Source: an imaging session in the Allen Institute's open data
# A motor cortex neuron that kept bursting after the rewards stopped

A mouse earning water with one neuron in its motor cortex won its first twelve trials and lost its last seven. That looks like a skill falling apart, but the neuron's bursts were as large at the end as at the start. The microscope image was fading to a third of its brightness, and the apparatus could barely detect them.

The successes are also less than they seem. Over the session, the neuron burst at least as readily between trials, when bursts earned nothing, as during them. It did so with six partner cells that had already joined it once during rest, before the task began. One of the best hints of a coming failure lay in a different cell, nearly unrelated to it, whose activity tended to be high seconds before missed trials. The session suggests that the task drew on a pattern of activity that upper motor cortex could already produce.

## The circuit and the task

The cells lie 125 micrometres below the surface of primary motor cortex, in the upper part of layer 2/3, in a six-month-old female mouse. Excitatory neurons in this layer excite one another, receive input from sensory cortex and thalamus, and feed the deeper neurons that carry motor commands out of cortex. Here they made the calcium indicator jGCaMP8s, which brightens when a cell fires. Eighteen cells chosen by the experimenter were followed about nine times a second, through three and a half minutes of rest and sixteen minutes of task. Activity is given as the percentage by which a cell's fluorescence exceeded its baseline.

One cell, the conditioned neuron, controlled a motorised water port. After a sound cue, the port stepped towards the mouth whenever this cell's brightness exceeded a fixed threshold. If it travelled 6 millimetres within ten seconds, a lick released water. The port then stayed at the mouth until the next trial, which waited until licking had paused and the cell was below threshold. The mouse won 33 of 56 trials. The port followed the neuron with a delay of about 0.85 seconds, caused by image processing. The apparatus also scheduled a few seconds of blue light after every trial, but the recording shows no flash, and none may have been delivered.

In other mice on this task, the conditioned neuron's average response roughly doubles over forty trials while most of its neighbours change little (Daie and colleagues, 2026, a preprint). This session went differently. How much earlier training the mouse had is not recorded here.

## The neuron switched on at once and grew no further

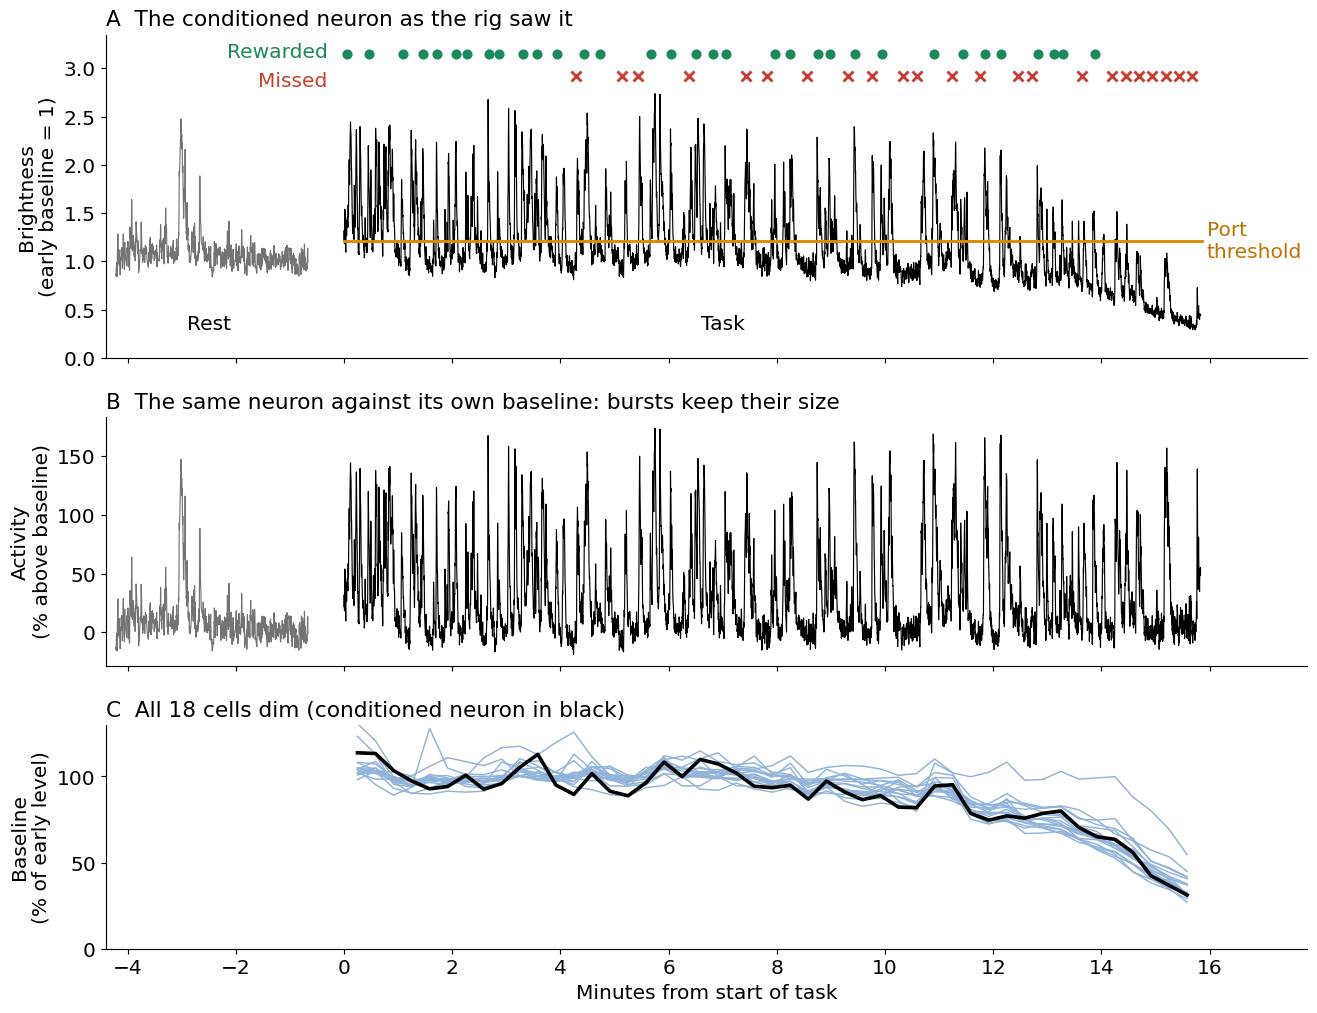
At rest the conditioned neuron was nearly silent. It spent 4% of the time more than 50% above baseline, mostly in one ten-second episode. In the task it spent 26% of the time there, and in the very first minute 48%. It produced 82 bursts, counting as a burst any rise past 60% after a quiet half second. The median burst peaked at 120% and lasted 3.6 seconds. Each probably contains many spikes, drawn out by the slow decay of calcium.

Practice added nothing to this. Across the four quarters of the task, the active share of time was 31%, 26%, 24% and 22%. Bursts slowed from 6.5 to 4.4 a minute. Their median peak was 124% in the first quarter and 117% in the last.

One measure does resemble learning. Activity in the second before reward averaged 75% over the first eleven rewards and 106% over the last eleven. But the trend is borderline (p = 0.04 to 0.09, depending on how it is measured), and the fading image meant that only larger bursts could win late in the session. Bursts beginning within trials, rewarded or not, grew slightly but not significantly, so a small learned gain remains possible.

A change that is complete within the first minute is more easily explained by a change of state than by new synapses. Water, cues and a moving port probably turned a still animal into an alert, active one, and this neuron may be driven in that state. A strategy carried over from earlier days would look much the same.

## The final collapse was largely optical

From about the eighth minute the cells began to dim, slowly and then steeply. By the end all 18 had lost brightness, and the median baseline was 33% of its early value. The threshold stayed fixed. Early on, the conditioned neuron had to rise 21% to move the port. On the last trial it would have had to rise about 270%, more than any burst it produced.

The neuron carried on bursting, though less often. Its last six bursts, all after the final reward, peaked 92% to 157% above baseline. Bursts and baseline shrank in proportion, as expected when less light is delivered or collected. The focal plane moved by only a micrometre or two. Loss of the water between lens and cranial window is a plausible cause, though only a guess.

A simulation of the port, tuned to reproduce the real outcomes, turns 8 of the 23 misses into successes when brightness is restored, including five of the last seven (four if each cue must again wait for quiet). Dimming does not explain everything: six misses came before it began, and most misses contained no timely burst. The mouse also still wanted water, at least up to its final reward. It took its last eleven rewards a median of 0.22 seconds after the port arrived, against 0.31 seconds for its first eleven, although its total licks per rewarded trial fell from 26 to 16.

## Bursts were not aimed at the trial

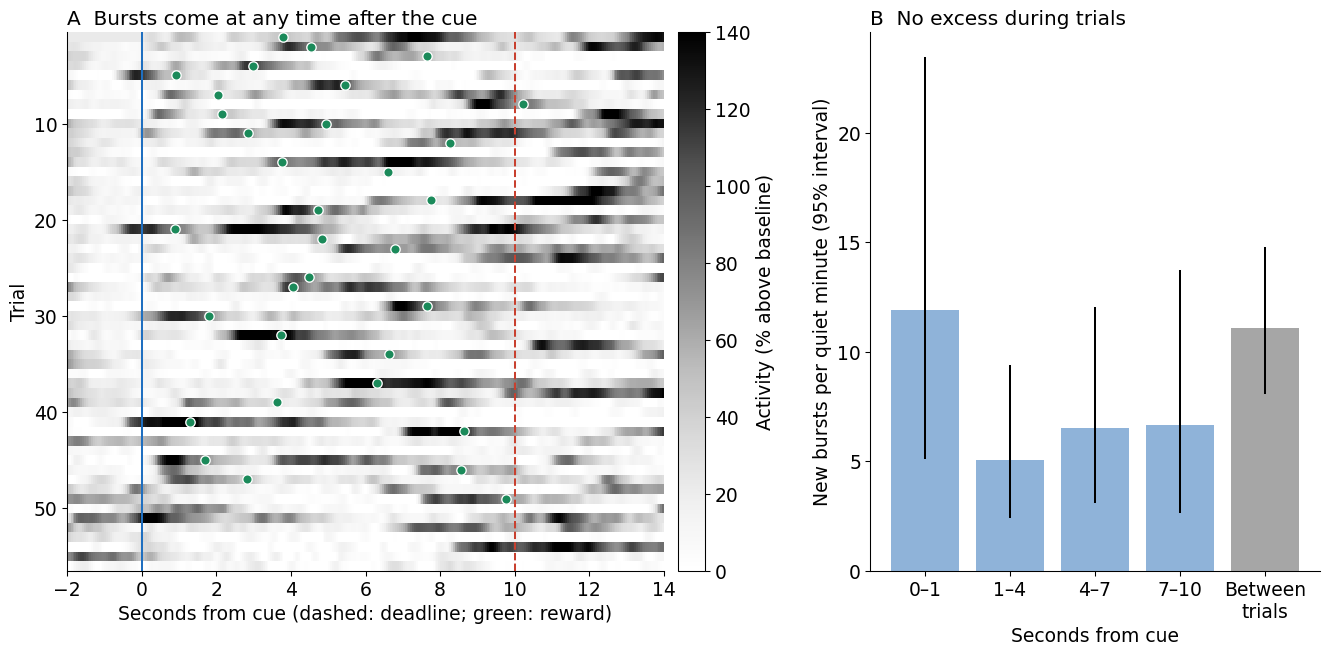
A neuron under skilled control should burst when bursting pays. This one began 47 of its 82 bursts between trials, about three quarters of them after a reward. The fair comparison is how readily a quiet neuron starts a new burst, since the task itself waits for quiet and ends on success. That rate was 6.7 per quiet minute during trials and 11.1 between them (p = 0.03), and leaving out the periods scheduled for blue light changed little. With other definitions of a burst the difference kept its direction but lost significance. The safe conclusion is that trials did not raise the rate.

The cue had little hold on the circuit. The conditioned neuron rose by an average of 11 percentage points just after it, about a tenth of a burst, and some of that may be rebound from the required quiet. None of the other 17 cells responded reliably. Successful trials took anywhere from 0.6 to 9.8 seconds. The four fastest were won by bursts that began 0.4 to 0.9 seconds before the cue and reached the port late because of the processing delay.

Two observations leave room for some cue control. Bursts started about twice as readily in the first second of a trial as later in it, though this rests on eight bursts (p = 0.12). And during the opening twelve successes the rate within trials was 18 per quiet minute, against about 11 between them. It fell to 3.5 over the next thirteen trials, while the image was still bright.

The likely mechanism is that the circuit bursts on its own schedule, and a ten-second window often catches a burst. One is usually enough: 70% of the port's steps on successful trials fell in the final second. With so forgiving a rule, there is little pressure to learn precise timing.

## The neuron belonged to a group that existed before the task

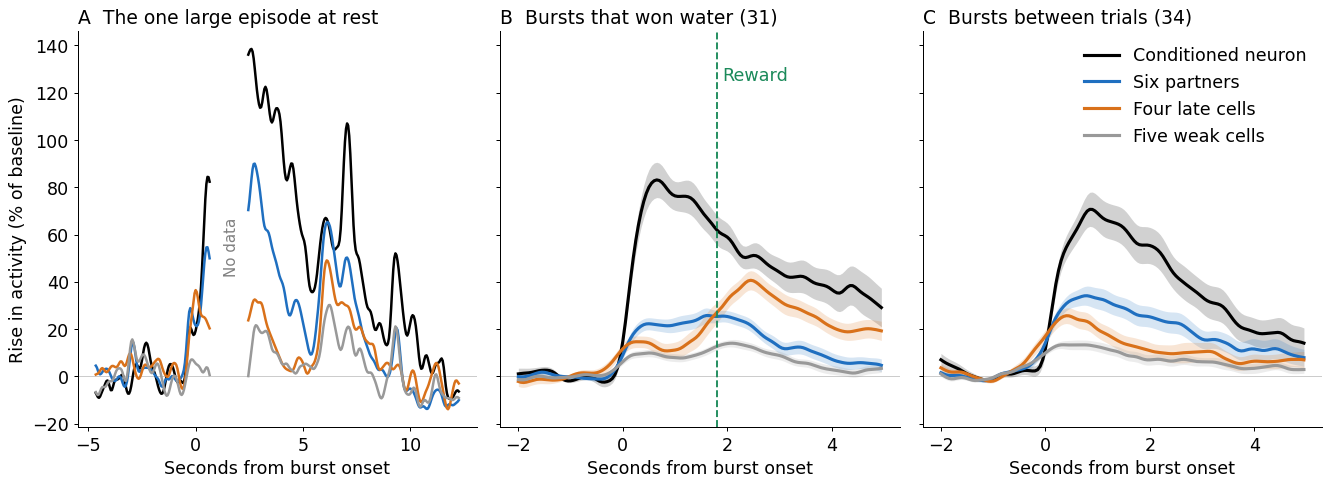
The figure shows the conditioned neuron with three groups of neighbours; bands are standard errors. These comparisons leave out the last two minutes of the task, when the image was dimmest.

Every one of the other 17 cells brightened when the conditioned neuron burst. Some of that is probably neuropil, the mesh of axons and dendrites whose glow mixes with each cell's signal. Five weakly responding cells, which rose about 10% in the first second, give a rough measure of this background. Six others stood out as partners. They rose 16% to 28%, against 56% for the conditioned neuron, and their activity correlated with it at 0.58 to 0.64.

Shared glow and tissue movement do not account for the partnership. With both discounted, the six correlations were still 0.34 to 0.48. In held-out stretches of the recording, the 17 neighbours predicted 55% of the conditioned neuron's variance, whereas the five weak cells alone predicted 23%. No two cells shared enough moment-to-moment noise to be the same cell counted twice.

The group had shown itself three minutes before the first trial. During the conditioned neuron's one large episode at rest, all six partners rose with it, by 33% to 85%. The weak cells averaged 9%, although three cells outside the group also rose by 40% to 50%. Across the 17 neighbours, the pattern in that episode resembled the pattern in task bursts (correlation 0.51, p = 0.04). It is only one episode, but it shows that the circuit could produce a similar pattern before that day's conditioning.

Common input, mutual excitation or both could bind such a group. These recordings cannot tell them apart. Because the cells were picked by hand, six in seventeen is not an estimate of how much of the cortex takes part.

## The surrounding tissue rose before the neuron did

Just before a burst, the rest of the field was already rising. The other cells reached half of their response a median of 0.16 seconds before the conditioned neuron did (95% interval 0.12 to 0.27 seconds). The lead was similar when events were timed from the neighbours instead. Much of it probably belongs to the shared background, since the weak cells were among the earliest, leading by about 0.3 seconds. The partners led by only 0.07 to 0.16 seconds, and by about 0.05 seconds with the background removed, less than the interval between samples. The conditioned neuron and its partners therefore rise almost together, apparently recruited by a wider event. Slower calcium accumulation in cell bodies than in neuropil could contribute to their lag.

That wider event may be a movement. Sideways motion of the brain sped up after 46 of 72 burst onsets (p = 0.001), and by a similar amount for bursts with no licks recorded nearby. Small shifts in depth correlated with the neuron's activity at 0.51, trailing it by about 1.6 seconds. Brain motion in the surrounding seconds accounted for 27% of the neuron's variance. The shifts were mostly under a micrometre and peaked after the bursts, so they are unlikely to have created the signal. They may betray a change of posture or a movement of the face, although the motion estimate lags somewhat and could itself be nudged by brightening cells. Movement-related activity is widespread in the mouse brain and strongest in motor regions (Wang and colleagues, 2025). The face video was not available to settle it.

Bursts were not all alike. Within trials the neighbours' rise was 21% of the conditioned neuron's own, against 37% between trials. The broader bursts, however, were mainly those that followed a reward, when the port was at the mouth and the mouse was often licking. In eleven bursts after misses the figure was 24%, much as within trials. The difference probably reflects licking and its aftermath, not more selective drive during trials.

## Other cells took over as the port arrived

A winning burst brought the port within reach about 1.5 seconds after its onset, and the mouse licked 0.26 seconds later. By then the conditioned neuron had passed its peak, and its activity fell by 29 percentage points around the reward, much as it did at that stage of unrewarded bursts.

Four late cells did the opposite, rising by 18 to 41 points in the second after reward, against about 6 for the weak cells. One of the partners joined them, with 16. The late cells were halfway up between 0.1 seconds before and 0.2 seconds after the first lick, so at least two began before any water was delivered.

Bursts between trials provide a natural control, since the same group fires but no port approaches and no water comes. Two to three seconds into such bursts, the four late cells had lost 3 to 17 points from their level in the first second. At the same stage of winning bursts they had gained 15 to 39 points. The second wave therefore depends on what the burst brings about, and is not an automatic sequel within the circuit.

For two of these cells, fresh water is not essential. In 34 bouts of unrewarded licking, the two strongest late cells rose by 22 and 23 points, compared with 41 and 32 at reward. Licking, or preparing to lick an approaching port, probably supplies much of their drive. The other two rose about as little as the background. The port's arrival, the tone that announces it and the water come too close together to separate further. Motor cortex pyramidal cells are known to respond to novel rewards and then habituate over a week of training (Lee and colleagues, 2022). These four showed no clear decline over 33 rewards.

## Two cells held long states of their own

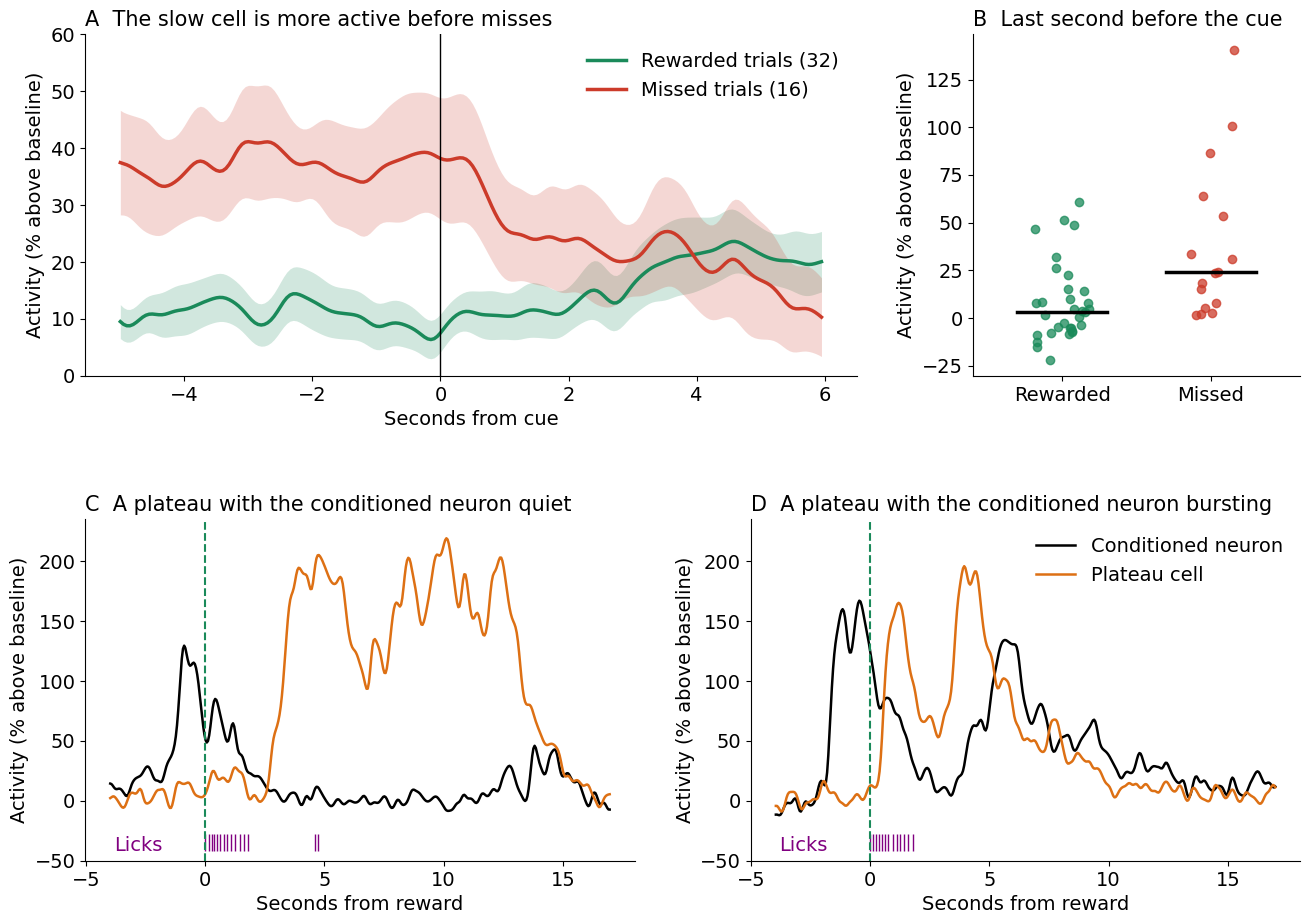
Two of the late cells were the least related of all to the conditioned neuron, with correlations of 0.15 and 0.06. Both could stay active for more than ten seconds.

The first, the slow cell, peaked about two seconds after reward and also had long active spells at other times. Its activity often preceded failure. In the second before the cue, its median activity was 24% ahead of 16 misses and 3% ahead of 32 successes, leaving out the first trial and the last seven. When it was more than 10% above baseline, the mouse won 9 of 20 trials. Otherwise it won 23 of 28. The difference was already present three seconds before the cue.

Given one miss and one success at random, this cell ranked them correctly 78% of the time, with 81% and 76% in the two halves of the session. The conditioned neuron's own level before the cue had no such power. The effect survived allowance for having searched 18 cells (p = 0.02), and separately for elapsed time, the previous outcome and focal depth, but was marginal with all of these together (p about 0.1). It was found after the fact and needs repeating. While the slow cell was active, the conditioned neuron started bursts less than half as readily within trials; between trials the difference was inconsistent.

An excitatory cell could suppress the bursting group through local inhibitory neurons, but nothing here demonstrates that. A simpler guess is that the slow cell marks a prolonged behaviour, such as grooming or holding a posture, that competes with whatever action drives the bursts. In other tasks, arousal and uninstructed movements predict how well mice perform (Hulsey and colleagues, 2024). The slow cell may be a one-neuron view of such a state.

The second, the plateau cell, was almost silent at rest. In the task it produced six plateaus lasting more than five seconds. All six began within four seconds of a reward, a window that covered only 16% of the time. The two longest lasted 13 and 11 seconds and averaged nearly 140% above baseline. One contained 22 licks and the other just two, so a plateau does not need continued licking. The conditioned neuron was quiet during these two but averaged 60% during another, and across all six it was no quieter than expected by chance (p = 0.3). The plateaus may reflect a lasting input that reward occasionally sets off.

## What this session suggests

In this one mouse, a pattern of layer 2/3 activity seen once at rest recurred about five times a minute in the task, without clearly growing or becoming tied to the cue. Whether a trial was won depended on whether that pattern arrived in time and, towards the end, on whether the microscope could still see it. Calling up an existing pattern may be the stage that precedes the selective strengthening seen in other animals. They show it within forty trials, but here a long feedback delay and a fading image may have worked against it.

